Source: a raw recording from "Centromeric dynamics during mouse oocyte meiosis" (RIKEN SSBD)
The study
Confocal time-lapses of mouse oocytes in meiosis, on SUMO, the PIAS SUMO ligases, Sgo2 and PP2A at centromeres, and on centromeric cohesion.

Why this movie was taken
It is one of several recordings of oocytes expressing mNeonGreen-PIAS(dn)-Rec8f(nc)-CENP-C, a dominant-negative PIAS tethered to kinetochores through CENP-C, with a Rec8 fragment that is, by its name, non-cleavable. Other recordings use a cleavable fragment, apparently for comparison. Rec8 is a meiotic cohesin subunit that separase can cut. Left panel: green, mNeonGreen on the fusion; magenta, H2B-mCherry (chromosomes); maximum projection of 10 planes 2.6 µm apart. Right panel: transmitted light, middle plane only. 145 frames, about 5.58 min apart, 0 to 803.2 min; 0.119 µm per pixel, field 30 µm. The stage at the first frame is not recorded. Smoothed, gamma 0.8, contrast fixed per channel for this movie, so weak signal can be mostly background; bleaching uncorrected. Depth is lost in the projection. 14 frames are missing and black. Jumps of the whole field are probably the microscope re-centring.
Question the movie was meant to answer (inferred): in an oocyte with this non-cleavable fusion, how do the chromosomes behave over time, and where and when is the fusion signal seen?

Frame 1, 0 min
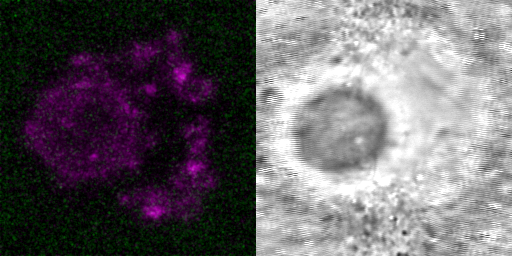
This mouse oocyte is still in prophase I arrest, with its germinal vesicle (nucleus) intact. Transmitted light shows a clear nucleoplasm holding one dense, round nucleolus about 10 µm across, within granular cytoplasm. H2B-mCherry marks decondensed chromatin that wraps the nucleolus and lies in patches toward the nuclear periphery. The brighter foci are probably compact heterochromatin, and no individual bivalents can be made out yet.

When arrest ends, Cdk1 activity normally breaks down the envelope and condenses the bivalents, which a spindle then aligns. At anaphase I, separase cuts Rec8 cohesin along the arms so homologues part, while Sgo2-PP2A protects centromeric Rec8 and keeps sister chromatids paired until meiosis II. SUMO ligases of the PIAS family are being tested as part of this centromeric control.

The fusion should hold dominant-negative PIAS at kinetochores through CENP-C. Its Rec8 piece probably serves as a linker: separase would free PIAS(dn) from a cleavable version, whereas this non-cleavable one should keep it there through anaphase I and beyond. For now the chromatin carries no centromeric foci. A weak diffuse signal in the mNeonGreen channel fills the cytoplasm at about twice its level in the nucleus, as expected if the fusion is already made but kept out of the intact nucleus; cytoplasmic autofluorescence could look the same.

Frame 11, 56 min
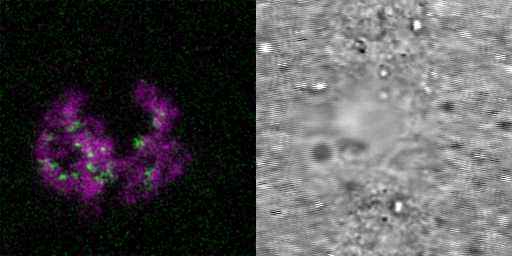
The oocyte has left prophase arrest: germinal vesicle breakdown falls between 39 and 50 min. The nucleus still has a clear boundary and a large, smooth nucleolus at 39 min; by 50 min both are gone. By 56 min granular cytoplasm surrounds a small clear zone and dark bodies under 3 µm across, probably nucleolar remnants. Cdk1 activity presumably drives this disassembly. Chromatin that was spread around the nucleolus and nuclear periphery has drawn into a denser, lobed mass, consistent with condensation, though single bivalents are not yet resolved.

Discrete mNeonGreen foci now sit on the H2B-marked chromatin, as expected for a fusion binding centromeres through CENP-C. No foci stand out from noise at 39 min, fewer than ten faint ones at 50 min, just after envelope loss, and about 25 clear ones at 56 min. Until breakdown the diffuse signal stayed lower in the nucleus than outside it, so a cytoplasmic pool probably reached the chromosomes only once the envelope opened, then loaded within minutes. Rising expression or kinetochore maturation could contribute.

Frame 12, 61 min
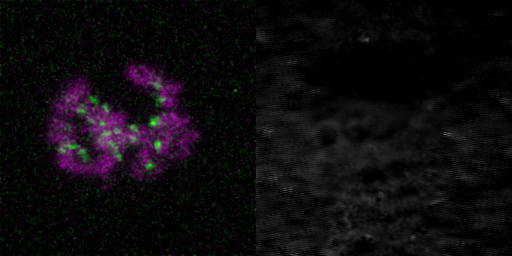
The fusion is still present at the centromeres it reached after envelope loss, but loading has slowed within this step. About 25 mNeonGreen foci stand out at both 56 and 61 min, nearly all on or at the edge of the H2B-marked chromatin. Their peak brightness and the total signal on chromatin rise by only about 10%, compared with a threefold jump in total signal between 50 and 56 min. Twenty bivalents should carry 40 sister-kinetochore pairs, so many centromeres are probably still clustered, overlapping in projection or too dim to see. Continued filling of binding sites from the newly admitted pool fits the small gain, though rotation or focus could also produce it.

Several foci line the chromatin edge facing the gap probably left by the nucleolus. Mouse centromeres lie near chromosome ends, and their heterochromatin often gathers around the nucleolus in prophase oocytes, so this may be inherited arrangement rather than spindle-driven movement. The chromatin remains lobed, without resolved bivalents or alignment. Transmitted light is too dim to judge spindle formation, but a round remnant persists nearby.

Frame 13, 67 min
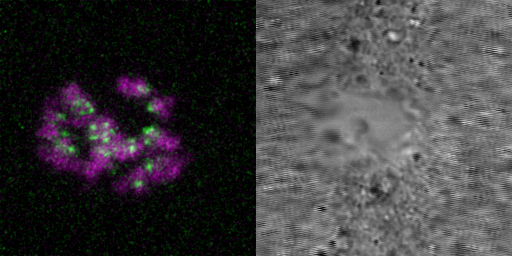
The bivalents are continuing to condense and beginning to individualise. The H2B-marked strand that arched around the nucleolar gap has broken into two compact clumps, about 2-3 µm across, each carrying mNeonGreen signal. Each may be one bivalent or a few still touching. The main mass also has sharper lobes and deeper gaps, as expected if condensin activity under rising Cdk1 is compacting the chromatin, although most bivalents remain tangled.

Centromeric foci are now rounder and crisper, roughly 25-35 in all, with several grouped closely within single lobes. Condensation probably separates neighbouring centromeres enough to resolve them. The total mNeonGreen signal on chromatin also rises by about 30% from 61 min, so more fusion is probably still loading.

Transmitted light, readable again, shows a smooth, organelle-poor zone about 10 µm across, overlapping the chromatin, with two small dark bodies probably left from the nucleolus. This is probably former nucleoplasm, where spindle microtubules would be expected to assemble, but neither a spindle nor chromosome alignment is visible.

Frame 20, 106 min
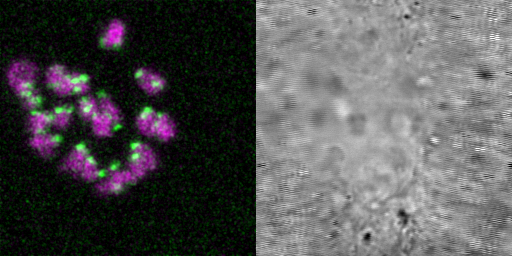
The oocyte has entered early prometaphase I: its bivalents have individualised and spread apart. The tangled mass of 67-73 min has become about ten compact bodies by 95-100 min, fewer than the 20 bivalents expected, so some still touch or overlap. The H2B-marked group lengthens from about 14 to 21 µm along one axis, while the organelle-poor zone grows to about 16 µm across by 89 min before its edge fades. Microtubules growing into a ball among the chromosomes probably push the arms outward, as known from other mouse oocytes, though no microtubules are labelled here.

mNeonGreen foci now cap the ends or edges of bodies, as expected for near-terminal mouse centromeres, and are brighter, so the fusion has probably continued to accumulate. By 106 min several bodies form an arc with centromeres facing its hollow. This could be the start of a chromosome ring around the spindle, with kinetochores toward microtubules, but projection could mimic it. No metaphase plate or homologue separation is visible.

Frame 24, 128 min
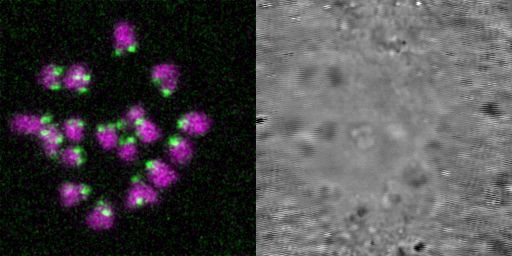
The bivalents are separating from one another and moving outward, with their centromeres facing inward. The ten or so bodies have resolved into about 17, close to the expected 20 bivalents, and the H2B-marked group has widened steadily from about 20 to 24 µm. In nearly every outer bivalent the mNeonGreen foci face the centre, so the arc seen earlier has become a radial pattern. This supports a microtubule ball that holds kinetochores and pushes arms outward, as known from other mouse oocytes. Bivalents inside the ring probably lie above or below it on that ball.

One outlying bivalent has kept two foci about 1.7 µm apart on its inner side since 112 min. They are probably its homologous centromeres, unstretched and not yet bi-oriented.

Several dark bodies in transmitted light now coincide with bivalents, so some earlier "nucleolar remnants" may have been chromosomes. The fusion remains at centromeres, and neither a plate nor homologue separation is visible.

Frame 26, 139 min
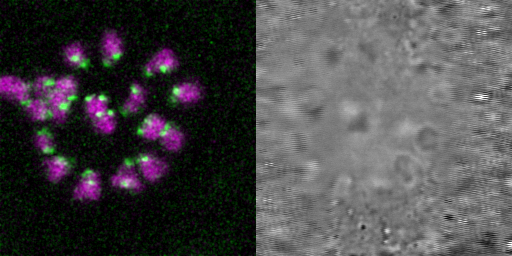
The bivalents are reorganising around the probable microtubule ball rather than spreading further. The group shortens along one axis from about 24 to 20 µm, without clear narrowing across it, while the outer bivalents form a more even ring and four or five on one side crowd together. Nearly all outer bivalents keep their mNeonGreen-marked centromeres facing inward. In other mouse oocytes, bivalents gather in a "prometaphase belt" around the forming spindle, and this could be one seen end-on. However, projection and rotation of the whole array could give a similar picture.

Inside the ring, two bivalents still carry paired centromeres about 1.5 µm apart on one side, as expected without tension. A third is now elongated, with foci at opposite ends about 2.8 µm apart. It may be an early attempt at bi-orientation, but may only have turned to a different view. The fusion remains centromeric, and neither a plate nor homologue separation is visible.

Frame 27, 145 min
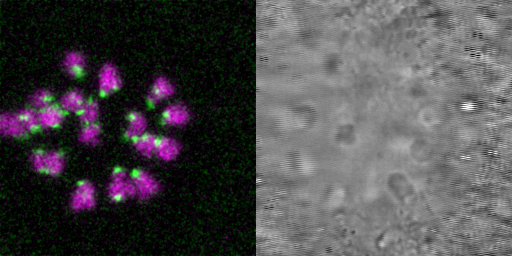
The bivalents are drawing together along one axis while still facing inward around the probable microtubule ball. The outer bivalents on one side have moved about 2 µm closer to those opposite, shortening the array beyond any whole-field shift; one outlier lags behind. This extends the trend seen at 139 min. It could reflect the ball beginning to change shape, but tilting of the array in projection would look similar, and its other axis is partly out of view.

Neighbours are also regrouping. A bivalent from the crowded side now touches the inner pair, and two formerly separate outer bivalents overlap. Such independent movements suggest labile microtubule attachments, as known from early prometaphase in other mouse oocytes.

The elongated inner bivalent still has mNeonGreen foci at opposite ends, but they are about 2.4 µm apart rather than 2.8, giving no support for growing bi-oriented tension. The fusion remains centromeric, with no plate or homologue separation.

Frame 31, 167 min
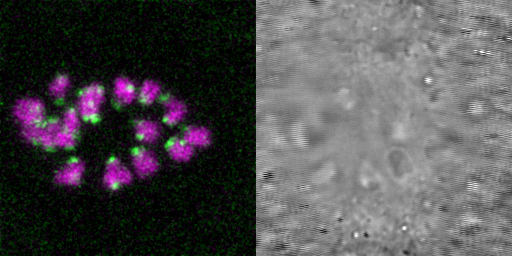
The bivalents are organising into an open, oval ring, consistent with a prometaphase belt forming around the probable microtubule ball. The inner bivalents have shifted to the rim, except for one just inside it, leaving a hollow free of chromatin. mNeonGreen-marked centromeres mostly still border this hollow. These changes of neighbours suggest real sliding along microtubules.

The group's short axis falls from about 19 to 14 µm, fastest after 156 min, while its long axis stays near 23 µm. A tilting ring would look like this, so a shape change of the spindle is not required; both may contribute.

The elongated inner bivalent held its foci up to about 2.7 µm apart at 156 min, but by 162 min they lay about 1.3 µm apart as it joined the rim. Its bi-orientation was therefore either transient or only apparent. A rim bivalent has instead kept one focus inward and one outward, 3.0-3.5 µm apart throughout; this stable arrangement is not proof of tension. The fusion stays centromeric, with no compact plate or homologue separation.

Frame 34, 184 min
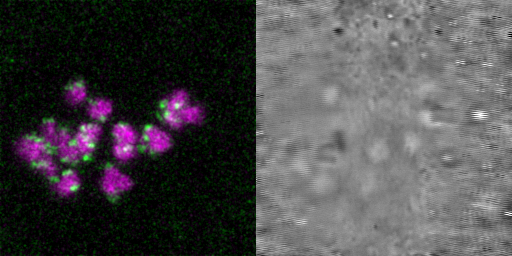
The oocyte is still in prometaphase, and its oval ring of bivalents has broken up rather than tightening into a plate. The hollow narrows by 173 min. By 178 min the ring is open on one side, with a crowded group at each end, and by 184 min two touching bivalents sit between those groups, where the centre was clear. The array stays about 22 by 14 µm, so its earlier shortening has paused. Movement of bivalents along microtubules and tilting of the belt could each produce this; the changes of neighbours favour some real movement.

Centromeres no longer all face inward: one outer bivalent shows mNeonGreen foci on its outward tip at 178 min, as expected if kinetochores are testing new attachments. The rim bivalent with opposed foci keeps them, now about 4 µm apart instead of 3. This suggests bi-oriented tension, although rotation into the image plane could add apparent distance. The fusion remains centromeric, and homologues have not separated.

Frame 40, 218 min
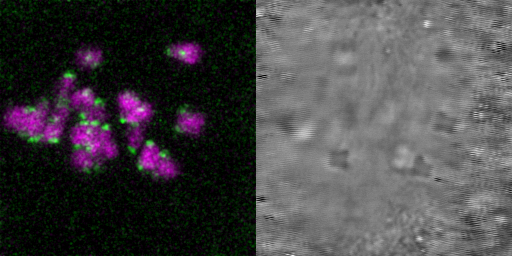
The oocyte stays in prometaphase, with its bivalents still exchanging neighbours rather than settling into a plate. The array remains 22-24 µm long, and its short axis has widened from about 14 to 16 µm. Two touching bivalents come apart between 195 and 206 min and lie about 8 µm apart by 218 min; both are full-sized and carry several foci, so this is probably independent movement, not homologue separation.

More bivalents now look stretched. One becomes a thin, dim H2B-marked rod with mNeonGreen foci about 4.4 µm apart at its ends by 206 min, and the opposed-foci rim bivalent reaches about 4.3 µm at 190 min before merging into a central group. Several such pairs point across the array's long axis, suggesting that kinetochores are being pulled toward opposite poles along a spindle axis that is starting to emerge. That axis is inferred, since no spindle is labelled. Outlying bivalents still turn: one with an outward centromere cap at 190-195 min later shows an inward focus, although overlap makes its identity uncertain. The fusion remains centromeric.

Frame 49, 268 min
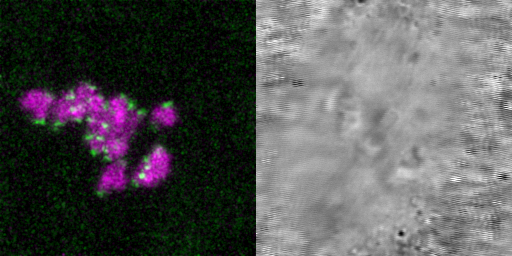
The bivalents are gathering toward the middle of the presumed spindle but have not yet formed a metaphase plate. Two bivalents lie well off the main group at 234-240 min, on opposite sides of it; neither is a separate outlier by 245 min. By 268 min most H2B-marked chromatin forms one lobed cluster with a few bodies apart, and the array has shortened from about 24 to 20 µm. Congression fits this best, although rotation and overlap in projection probably contribute.

A spindle axis becomes visible in transmitted light: from about 223-234 min fine parallel streaks, probably microtubule bundles, fan away from one side of the chromosomes, roughly across the array's long axis, and tilted streaks are seen again at 245 and 262 min. They support the axis inferred from the stretched bivalents, although only one side is clearly streaked.

One slender bivalent keeps mNeonGreen foci at opposite ends, about 3.4 µm apart, from 218 to 234 min. One outlier has moved in and elongated by 240 min; at 245 min a rod in that region, probably the same bivalent, reaches about 5 µm yet remains continuous. This strengthens the case for bi-oriented tension resisted by arm cohesion and chiasmata. Other bivalents still have their foci on one side at 268 min, so attachment is probably uneven. The fusion remains centromeric, and no homologue separation is visible.

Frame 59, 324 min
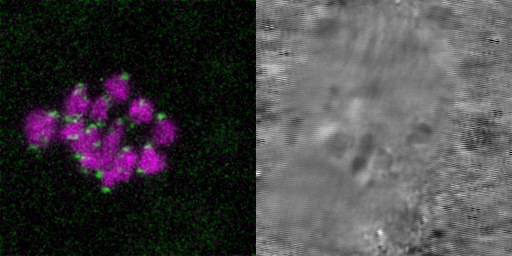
The oocyte now has stronger signs of a bipolar spindle, and more of its bivalents are aligning with it, though it is still in prometaphase. The fine parallel streaks seen since about 223 min, probably microtubule bundles, continue to run away from one side of the chromosomes, roughly across the array's long axis, supporting a lasting spindle axis.

Several bivalents now hold mNeonGreen foci at opposite ends along this axis. One or two near one end of the array, whose foci lay on one side at 268 min, show foci about 4-5 µm apart by 296-312 min. At 312 min a central group has centromeres along both pole-facing edges, about 5 µm apart. Error correction, replacing one-sided with bi-oriented attachments, is the likely cause, although bivalent identities are uncertain.

The cluster seen at 268 min resolves into a dozen or more bodies while the array stays about 18 by 14 µm, so overlap probably exaggerated that congression. Bivalents remain staggered along the axis, with no plate or homologue separation, and the fusion stays centromeric.

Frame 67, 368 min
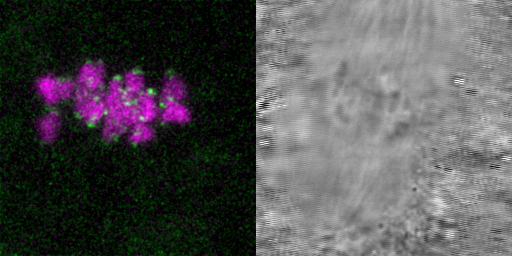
The bivalents are congressing, and a loose metaphase-like plate is starting to form across the spindle. The H2B-marked array narrows along the presumed spindle axis from about 14 to 10 µm while staying 18-20 µm long. Much of this happens by 346 min, when a bivalent lagging toward one pole rejoins the group and the central gap closes. Bi-oriented pulling and pushing on chromosome arms probably both contribute, although overlap may exaggerate the compaction.

Fine streaks stay roughly perpendicular to the array as both tilt at 346-351 min and realign by 368 min, when fainter streaks also appear on the opposite side. This strengthens the case for a bipolar spindle that carries the bivalents as it turns.

mNeonGreen-marked centromeres lie along both pole-facing edges but also within the mass, so alignment is incomplete. At one end, two bodies part slightly with foci between them. Separating homologues would normally lead poleward with their centromeres, so these are probably neighbouring bivalents. Neither anaphase nor loss of the fusion is visible.

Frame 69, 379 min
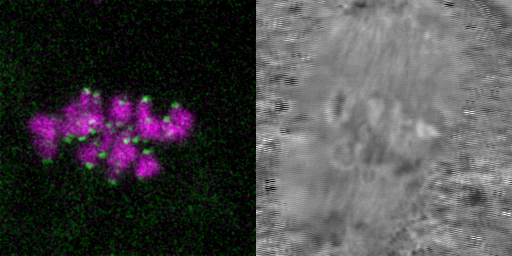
The oocyte is still in prometaphase: its bivalents are shifting along the spindle axis, and the loose plate has opened slightly rather than tightened. The H2B-marked array widens along that axis from about 10 to 11 µm. By 379 min, three or four bodies form a second tier on one side, behind a gap that was partly filled at 368 min. This suggests oscillating, unbalanced pulling, although tilting could also expose the gap.

The two tiers look like separating homologues but probably are not. mNeonGreen-marked centromeres line the gap as well as the pole-facing edges, and one body in the second tier carries foci at both ends, about 3 µm apart, as a whole bi-oriented bivalent would. Another bivalent in the larger tier has a narrow tip drawn out toward a pole with a focus at its end, suggesting tension on its kinetochore.

Fine streaks remain visible on both sides, supporting a bipolar spindle. The fusion stays centromeric, and no anaphase is visible.

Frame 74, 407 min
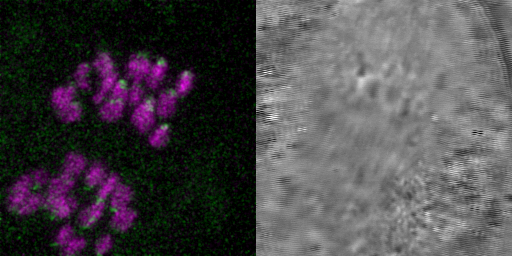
The oocyte has entered anaphase I. At 402 min the H2B-marked bivalents still form one group, but by 407 min two groups lie about 14 µm apart, with a chromatin-free gap between them. Separase has presumably cut arm Rec8 abruptly and nearly synchronously, releasing homologues to opposite poles; spindle elongation may add to the distance. Faint streaks in the gap are probably midzone microtubules.

Just before, the bivalents never tightened into a plate. They stayed staggered and the array lengthened along the spindle axis from about 9-10 to 12 µm, so anaphase began despite imperfect alignment. The meiosis I checkpoint is known to respond only weakly to a few misaligned chromosomes [PMC3898714].

mNeonGreen foci remain after separation, many on the pole-facing side of bodies in one group, as expected for centromeres leading. Their number hardly changes (about 33 at 402 and 407 min) while their contrast dips slightly, continuing a gradual decline through prometaphase. This persistence fits a non-cleavable fusion but does not prove it, because foci also remain after homologues part in two recordings of the cleavable version. Each group shows about ten or more resolvable bodies, too few and too overlapped to tell whether sister chromatids remain paired.

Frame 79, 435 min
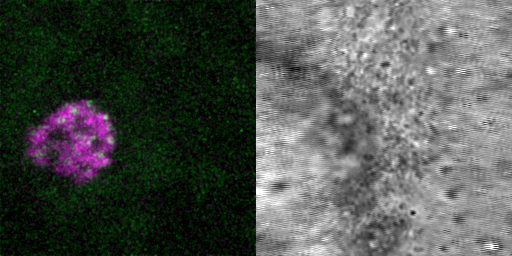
The oocyte is passing from anaphase I into telophase I, and the homologue group still in view is gathering into a compact cluster. Both groups are visible at 413 min, centred roughly 14-15 µm apart. From 418 min only one remains clearly visible, probably the one nearer the cell edge; the other has probably left the imaged volume. Which group will enter the polar body is therefore unresolved, and no completed extrusion is visible.

The remaining bodies are separate at 418 min, join into an open ring by 429 min and form a rounded mass about 10 µm across by 435 min. Spindle-pole pulling followed by chromosome clustering at mitotic exit, as Cdk1 activity falls, would explain this. An end-on view contributes to the rounding, and partial decondensation is possible, but no nuclear envelope can be identified.

mNeonGreen foci, faint at 413-429 min, are distinct again at 435 min across the mass. This supports depth or motion, rather than cleavage, for their earlier dimming. Whether sister chromatids remain paired cannot be resolved.

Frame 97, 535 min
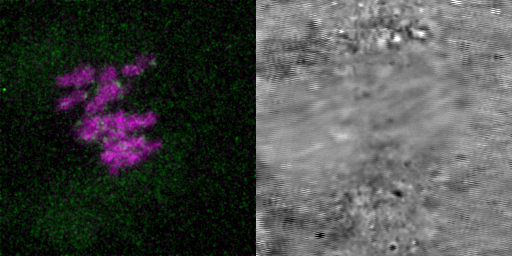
The oocyte has passed from meiosis I into prometaphase II without visibly rebuilding a nucleus. Until 469 min the H2B-marked chromosomes stay in a tight ball, 8-10 µm across and smallest near 452 min. They loosen into lobes from about 480-491 min and lie scattered as separate bodies and rods by 508 min, probably because rising Cdk1 activity allowed a new spindle to assemble and spread them. By 535 min streaks, probably microtubule bundles, fill an organelle-poor zone, and many chromosomes lie parallel to them.

A body clearly apart from the group at 513-524 min is no longer separate at 535 min; it may have congressed or left the imaged volume. The group in view lay nearer the cell edge just after anaphase I, but it now builds a large spindle between granular regions, so it is probably the oocyte's set; polar body extrusion itself is not seen.

mNeonGreen foci persist but become less distinct as the ball opens and stay faint at 519-535 min; loss of overlap between stacked centromeres, bleaching, depth or partial loss could explain this. A weak diffuse signal now fills the granular cytoplasm and is lower in the spindle zone. About a dozen bodies resolve, up to 5 µm long. Some could be single chromatids aligned with microtubules, but overlap prevents telling them from paired sisters, so centromeric cohesion remains unjudged. No plate has formed.

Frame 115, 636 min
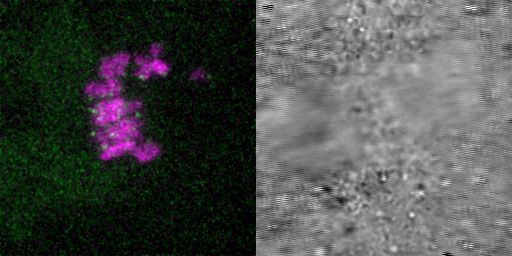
The oocyte is in prometaphase II and building only a partial metaphase plate. The H2B-marked chromosomes narrow along the spindle axis from about 10-12 to 8 µm by 586 min, consistent with congression. They then spread and shift again; by 636 min a compact central column, about 6 µm wide, has a group displaced toward one pole. Organelle-poor zones, with streaks on both sides for much of this time, support a bipolar spindle.

Small, often dim bodies about 1.5-2 µm across appear 7-10 µm from the middle of the plate, toward both poles, from about 563 min. At 569 min a slightly larger one nearer the plate carries a clear mNeonGreen focus on its outer, pole-facing side, as a chromosome or chromatid attached to one pole would. They may be single chromatids released early, implying weakened centromeric cohesion, but unaligned whole chromosomes seen end-on remain possible, and similar off-plate bodies occur in one recording of the cleavable fusion. No synchronous anaphase II occurs.

Centromeric foci stay about as faint as at 519-535 min, yet remain roughly twice the noise level, and several line both pole-facing edges by 636 min. The fusion therefore remains centromeric without a visible further loss.

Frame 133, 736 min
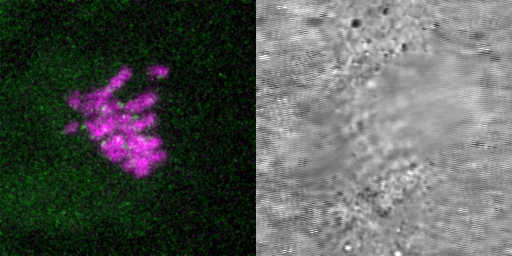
The oocyte remains in meiosis II, with a bipolar spindle whose chromosomes repeatedly approach a plate but do not hold one. The group displaced toward a pole at 636 min is no longer separate by 653 min. The array then tilts, and streaks at 736 min tilt with it, so the spindle probably turned too. The plate is tightest around 686-692 min, about 7 µm along the spindle axis, but loosens by 697-703 min and again by 736 min, when several rods splay toward one pole.

Small H2B-marked bodies, about 2 µm across, recur beyond both sides of the plate. At 731 min one carries its mNeonGreen focus on its plate-facing side, so not every stray body leads toward its nearer pole with its centromere; some may be on their way back. Single chromatids, which lack a sister to balance pulling, are one explanation and would mean that centromeric cohesion failed in part. Unaligned whole chromosomes are another, since identities cannot be followed and stray bodies also recur beside the meiosis II chromosomes in one recording of the cleavable fusion.

mNeonGreen foci persist at nearly unchanged contrast, many now inside the mass between poleward-pointing arms, as expected for sisters still joined at centromeres. Some dyads therefore probably remain intact. No synchronous anaphase II occurs; normal oocytes are known to arrest at metaphase II.

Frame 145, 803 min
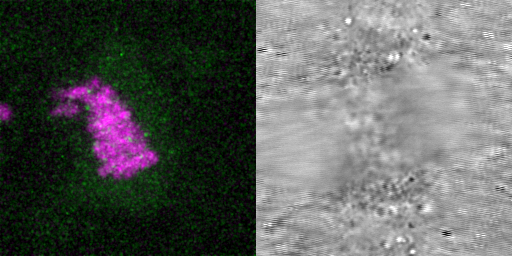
The oocyte ends the recording in meiosis II with one of its more compact plates, but some chromosomes still escape it. The H2B-marked array tightens along the spindle axis from about 8-9 to 6 µm, mostly between 747 and 759 min, then grows ragged at 781-792 min before compacting again by 803 min. Streaked, organelle-poor zones flank it, as expected for a bipolar metaphase II spindle.

A compact body, probably the one near the plate at 736 min, stays about 10-11 µm from plate centre toward one pole from 747 to 781 min. It then seems to return: at 786 min two small touching bodies lie about 7-8 µm out, at 792 min one lies about 6-7 µm out, and by 798 min none is separate. Toward the other pole, a thin rod is drawn out from 770 min with a denser tip; between 786 and 792 min a small body appears beyond it, probably parted from that tip, and remains about 10 µm from the main plate at 803 min while the rods shorten again. Parting sisters could look like this, favouring partly lost centromeric cohesion, but two neighbouring chromosomes in line, or unaligned dyads, cannot be excluded.

Most chromosomes do not part in a synchronous anaphase II. Faint mNeonGreen foci remain on the chromosomes at about the same contrast as since early meiosis II, so centromeric fusion probably persists. The diffuse signal lies mainly beside the ends of the plate, over granular cytoplasm. This movie alone cannot show that the fusion caused the misalignment.

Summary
Meiosis I normally separates homologues by cleaving arm cohesin while protecting centromeric cohesin, so that sister chromatids stay paired until meiosis II. The oocyte began in prophase arrest, with a weak diffuse mNeonGreen-channel signal lower in the nucleus than in the cytoplasm. Its germinal vesicle broke down between 39 and 50 min, and the fusion then loaded onto centromeres, faintly at 50 min and clearly by 56 min. By 128 min about 17 of the expected 20 bivalents were resolved, with centromeres facing inward around a probable microtubule ball. They then formed a loose belt (about 167 min) and exchanged neighbours. More bivalents stretched between opposed centromeres (from about 206 min), as expected when bi-oriented pulling is resisted by cohesion and chiasmata. Streaks from about 223-234 min suggest a spindle axis, with both sides streaked by 368 min.

Without forming a tight plate, homologues separated between 402 and 407 min, presumably after separase cut arm cohesin. The chromosome group that stayed in view clustered by 435 min, loosened from about 480-491 min and scattered by 508 min without visible nuclear rebuilding. A meiosis II spindle followed by 535 min. Its plate formed and loosened repeatedly, was compact around 759 and 803 min, and still left a chromosome body outside at the end.

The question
The movie answers this partly. Chromosome behaviour is clear through anaphase I: inward-facing bivalents at 128 min, stretched ones around 218 min, and two groups at 407 min. mNeonGreen was absent from chromosomes at 0-39 min, distinct at centromeres from 56 min, and present in fainter foci after separation to the end (407, 435, 636 and 803 min). Focus contrast fell gradually from about 130 min and through anaphase I, was fairly steady from about 490 min, and stayed about twice the noise. This fits a fusion that resists separase, but foci of similar visibility also persist after anaphase I in two recordings of the cleavable version, so persistence in this display does not demonstrate resistance; bleaching, depth and separate contrast scaling limit the comparison. Meiosis II alignment was incomplete (563-803 min), possibly with single chromatids, but sister cohesion was not resolved. Stray chromosome bodies also occur in one of those cleavable recordings, while the other forms a compact plate late in its recording, so the defect cannot be assigned to persistent PIAS(dn).

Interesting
1. Small H2B-marked bodies lie beyond both sides of the meiosis II plate (563-803 min). One sits 10-11 µm out and then rejoins the plate (747-798 min); another seems to part from a stretched rod between 786 and 792 min. They could be single chromatids, implying partial cohesion loss. Confidence is low, since unaligned dyads could look similar and one cleavable recording shows stray bodies too. Chromosome spreads counting centromeres per body, with Sgo2 and Rec8 staining, in many oocytes of both kinds, would test this.

2. Anaphase I began while bivalents were still staggered (402-407 min). The staggering is fairly certain; its cause is not. The meiosis I checkpoint is known to respond weakly to a few misaligned chromosomes [PMC3898714], but disturbed kinetochores could contribute. Imaging Mad2 and securin alongside uninjected controls would separate these.

3. The fusion seems to wait in the cytoplasm until envelope breakdown, then fills centromeres within minutes (50-56 min). In meiosis II a weak diffuse signal again lies mainly over granular cytoplasm and is lower in the spindle zone, so it is more likely a soluble pool or autofluorescence than fusion shed into the spindle. Confidence is moderate for the distribution and low for the source. Uninjected oocytes would measure autofluorescence, and FRAP of the foci would show whether centromeres still exchange with this pool.

